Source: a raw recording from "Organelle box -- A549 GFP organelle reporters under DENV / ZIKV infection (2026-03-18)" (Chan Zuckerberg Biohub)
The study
Live A549 human lung adenocarcinoma cells, each well carrying one of six GFP-tagged organelle markers, were imaged in 3D every 6 h on a spinning-disk confocal: two uninfected wells, one Dengue-virus well and one Zika-virus well per marker.

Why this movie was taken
It is one of nine fields from the Zika well (D2) for the TOMM70 marker, part of a collection for comparing organelles and cell shape between infected and uninfected wells; it was not chosen for any event. Left: GFP-TOMM70 (mitochondrial outer membrane), a maximum projection that may not span the whole cell depth, gamma 0.7; the brightest parts can saturate. Right: label-free phase, one plane, reconstructed from brightfield. Both panels show the same field, 0.353 µm per pixel. There are four frames, at 0, 6, 12 and 18 h after the first; filming began a few hours after virus was added (exact delay and dose not given). No channel shows which cells are infected. Cells can move, divide or detach unseen between frames. Bleaching, drift and focus are uncorrected. Fields of one well may overlap and are not independent replicates.

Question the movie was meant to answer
In a well given Zika virus, do the mitochondrial marker's distribution and brightness, and the cells' shape and number, change over 18 h, and if so how?

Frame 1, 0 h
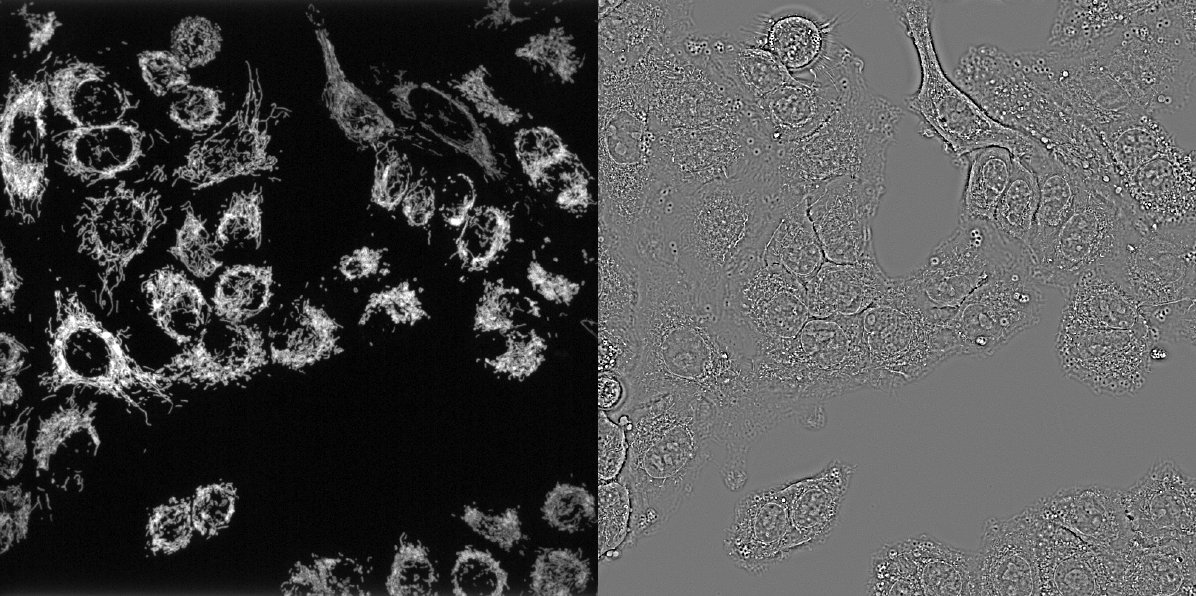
The mitochondria in these A549 lung epithelial cells are outlined by GFP-TOMM70, an outer-membrane receptor that passes chaperone-bound precursor proteins to the import machinery. In other work it also binds MAVS and supports antiviral signalling. Mitochondria are normally remodelled by fusion, fission and transport along microtubules. Zika virus replicates on rearranged ER membranes, which touch mitochondria, and other studies report either fragmentation or elongation depending on the cell type. The experiment asks whether mitochondria and cell shape change as infection could progress.

At this point most cells are alive, flat and joined into islands beside open substrate. Many keep tubular networks around a dark nucleus, with filaments running into the periphery, while the elongated cell at the gap aligns its mitochondria along its tail. Other cells hold shorter, denser mitochondria in a crescent on one side of the nucleus. Such crescents could reflect early infection, but polarity and ordinary variation would look the same, and there is no pre-virus frame. Marker brightness also varies between cells, probably through expression and cell thickness. One rounded cell, anchored by fine retraction fibres and with mitochondria spread throughout, is probably in mitosis. Widespread cell damage is not evident, so this is the reference state, not an uninfected baseline.

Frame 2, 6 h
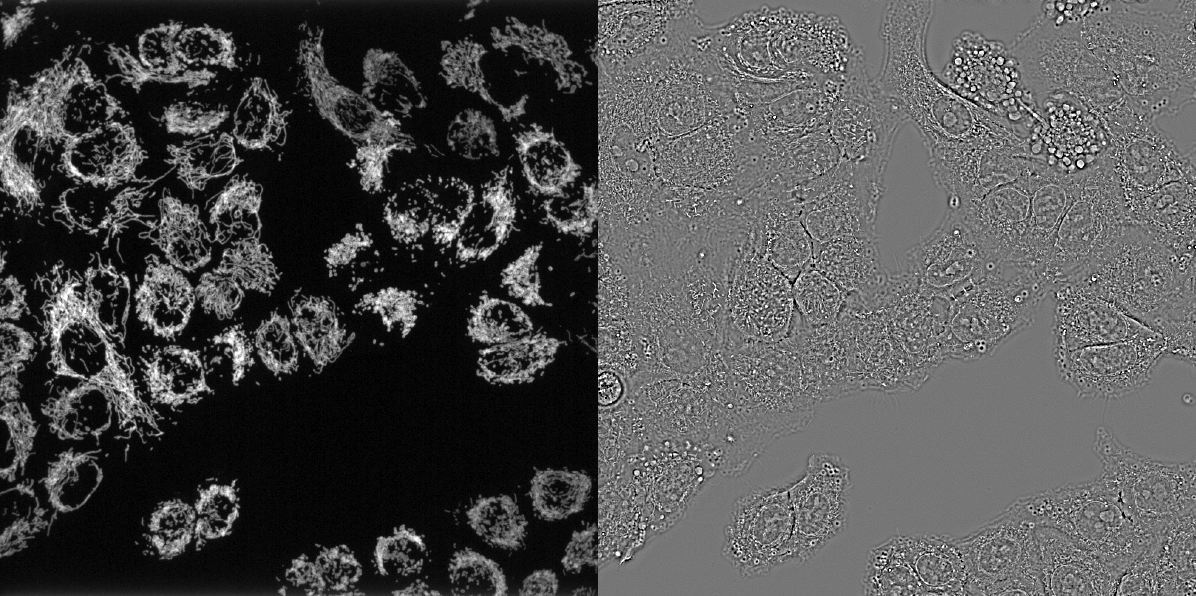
The cell beside the elongated cell has probably divided. At 0 h it was one flat cell with unusually dim GFP-TOMM70 around a large nucleus; now two contracted cells, equally dim and joined by a thin bridge, sit along the same line. Round blebs or vesicles stud both, and this is not good evidence of death: their dim mitochondria remain a textured or tubular network rather than a diffuse haze, and in an uninfected well a cell likewise became a beaded pair over the same six hours. Blebbing is known in cytokinesis and spreading as well as in apoptosis (PMC6391022), so a dying pair is possible but less likely. A third beaded cell is cut off by the top of the field.

Most cells stay flat and joined, and a close, granular pair now sits where the mitotic cell was, probably its daughters.

Mitochondrial shape is diverging. Many central cells hold long, looping tubules, consistent with fusion outpacing fission, while two cells beside the gap, already clumped, now carry separate round beads and tiny rings, consistent with fission or swelling. Uneven infection could produce this mix, but so could differences in stress or cell cycle.

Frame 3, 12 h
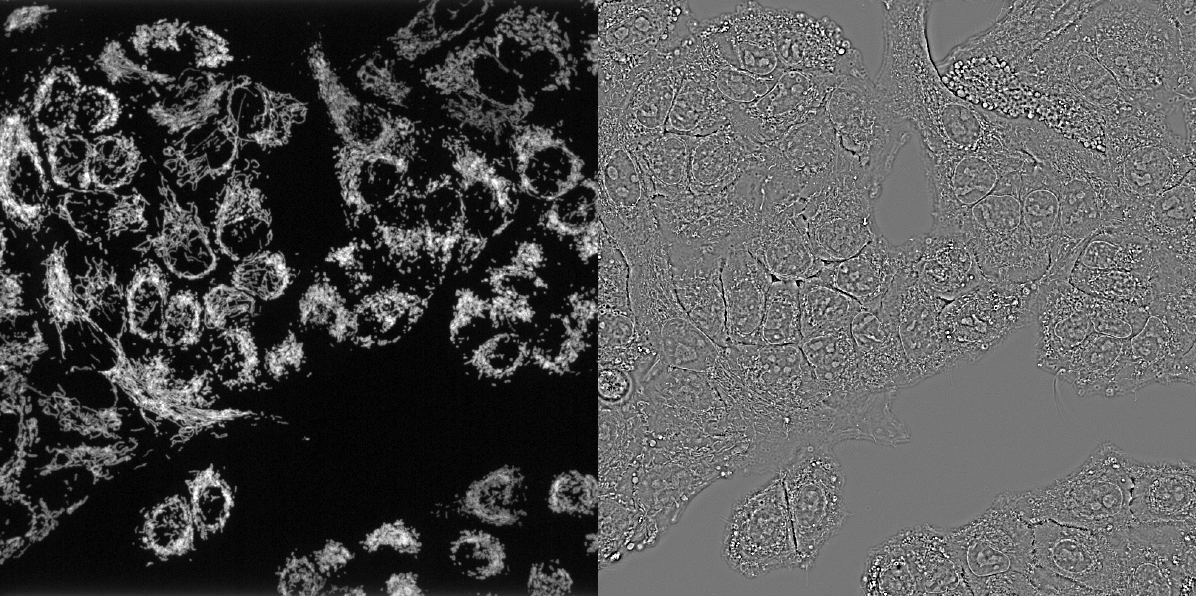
The population is still growing and moving, with no wave of cell loss, and open substrate has fallen from about 19% to 15% of the field since 6 h. In the upper part of the left-hand island, two cells that each had one mitochondrial ring are now replaced by close pairs of smaller rings, most simply explained by divisions in the unseen interval. A cell at the island's edge has pushed a thin lamella into the open substrate, and its mitochondria trail toward it in parallel bundles, probably along microtubules aligned with migration.

The mitochondrial split persists: several central cells keep long tubules, while cells bordering the gap and much of the right-hand island hold short, clumped pieces. The probable daughters of the first mitotic cell have also moved to the short state, with dense crescents where they had rings at 6 h. Fission may therefore dominate in more cells, although infection, stress and cell-cycle stage could each contribute.

The beaded pair beside the elongated cell has apparently re-spread into a strip, still studded with vesicles, that contains two separate lobes of dim, networked mitochondria. Both cells therefore seem to be alive, as expected of daughters flattening after division, although slow vacuolating injury remains possible.

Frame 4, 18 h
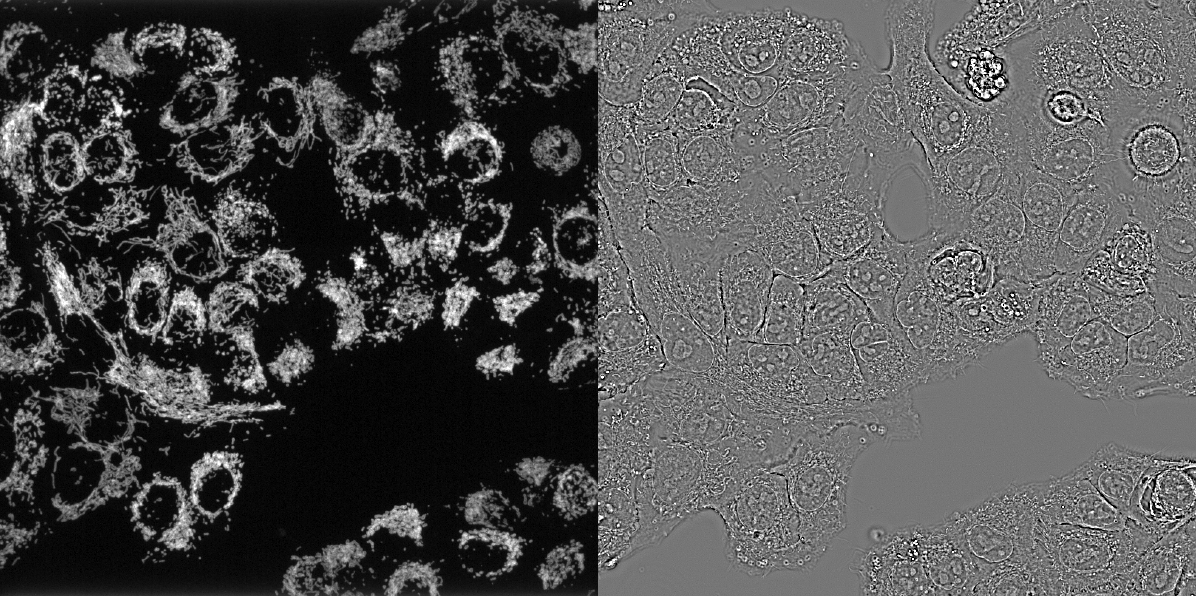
Cell death now becomes clear where the beaded strip lay: a compact, refractile cluster of blebs holds a small condensed clump of mitochondria, and a dense rounded body with a tail sits nearby. At least one of the two cells in the strip has probably died since 12 h; a flatter vesicle-studded cell still adjoins the cluster, so not every beaded cell was lost. Several other cells have become contracted and granular, suggesting further stress or death, although uninfected wells contain refractile, contracted cells at this time too.

In the right-hand island several cells pack short mitochondria into compact patches on one side, but others beside the gap keep them around the nucleus, and stray pieces are about as common as at 12 h. The cells have therefore not drawn in their mitochondria as a group. Transport toward the microtubule-organizing centre could make the patches. In A549 cells Zika replication sites gather there, and West Nile virus condenses mitochondria beside its sites by 30 h (PMC13288479), so infection could contribute, but crowding and stress could too. Long tubules persist in many left-hand cells, though one upper-left sibling pair has broken into separate beads while the pair beside it keeps tubules.

One newly rounded cell spreads its mitochondria around a dark centre, as in mitosis, and the separate pair at the lower left has joined the island, so survivors still divide and spread. Without an infection marker, these changes cannot be assigned to Zika.

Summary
A549 mitochondria form a network shaped by fusion, fission and microtubule transport, reported here by GFP-TOMM70 on their outer membrane. At 0 h most cells were flat and joined; tubular networks coexisted with dense one-sided crescents. By 6 h many central cells held long looping tubules, while cells beside the gap carried beads and tiny rings. Beside the elongated cell, one dim cell had become a bleb-studded pair joined by a bridge, probably daughters. At 12 h that pair had re-spread with networked mitochondria, close pairs of smaller mitochondrial rings elsewhere indicated further divisions, and an edge cell extended a lamella with parallel mitochondrial bundles behind it. Short, clumped mitochondria were common in the right-hand island. By 18 h several of those cells had compact patches to one side, yet tubules persisted in many left-hand cells. At least one cell had died where the beaded strip lay, more cells looked contracted and granular, and another had rounded, probably in mitosis. Open substrate fell from about 24% to 12% of the field. Stress or death thus accompanied continued growth, without general collapse.

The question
Partly. Mitochondrial distribution did change in some cells: long tubules and separate beads diverged at 6 h, and short or clumped mitochondria became more common in some cells by 12 h, chiefly on the right, without further overall packing by 18 h. Averaged over the field, the local alignment of mitochondria, higher where tubules are long and parallel, fell about 7%. It fell 8% in two other fields of the Zika well and 1 to 4% in three uninfected fields. That hints at an infection effect, but one Zika well and a small difference cannot establish it, and crescents and clumps also occur without virus. GFP-TOMM70 brightness showed no common change: its median in mitochondria stayed within about 4%, though bleaching, focus and saturation limit this. Cells became more crowded and probably more numerous despite losses. Uninfected fields also filled in, losing about half or more of their open substrate, and contained bleb-covered and dying-looking cells. Neither growth nor the deaths here therefore point to Zika, and infected cells are unmarked.

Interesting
1. The bleb-studded pair at 6 h was probably a recent division, re-spread as a strip at 12 h, with at least one cell apparently dead by 18 h. Its two members shared the parent's unusually dim GFP-TOMM70, and an uninfected well shows a beaded pair after division. Death after division could reflect infection, mitotic error or ordinary turnover. Lineage is moderately certain, cause unknown. Imaging every 10 minutes with chromatin and caspase reporters, followed by viral antigen staining, would separate these.

2. Two cells beside the gap seemed to stay clumped from 0 h through at least 6 h, while tubular cells persisted nearby; at 18 h one upper-left sibling pair was beaded and its neighbouring pair tubular. Mitochondrial state may run in lineages, perhaps set by cell cycle, stress or infection. Confidence is moderate for the contrast, low for the cause. Pre-virus imaging, lineage tracking and a live infection reporter would test it.

3. The gap beside the elongated cell shrank steadily, from about 970 µm² at 0 h to 200 µm² at 18 h, so surviving cells still close gaps. I am confident of narrowing, not mechanism: crawling or an actomyosin ring could do it. Actin and myosin imaging with myosin inhibition, in infected and uninfected wells, would help.

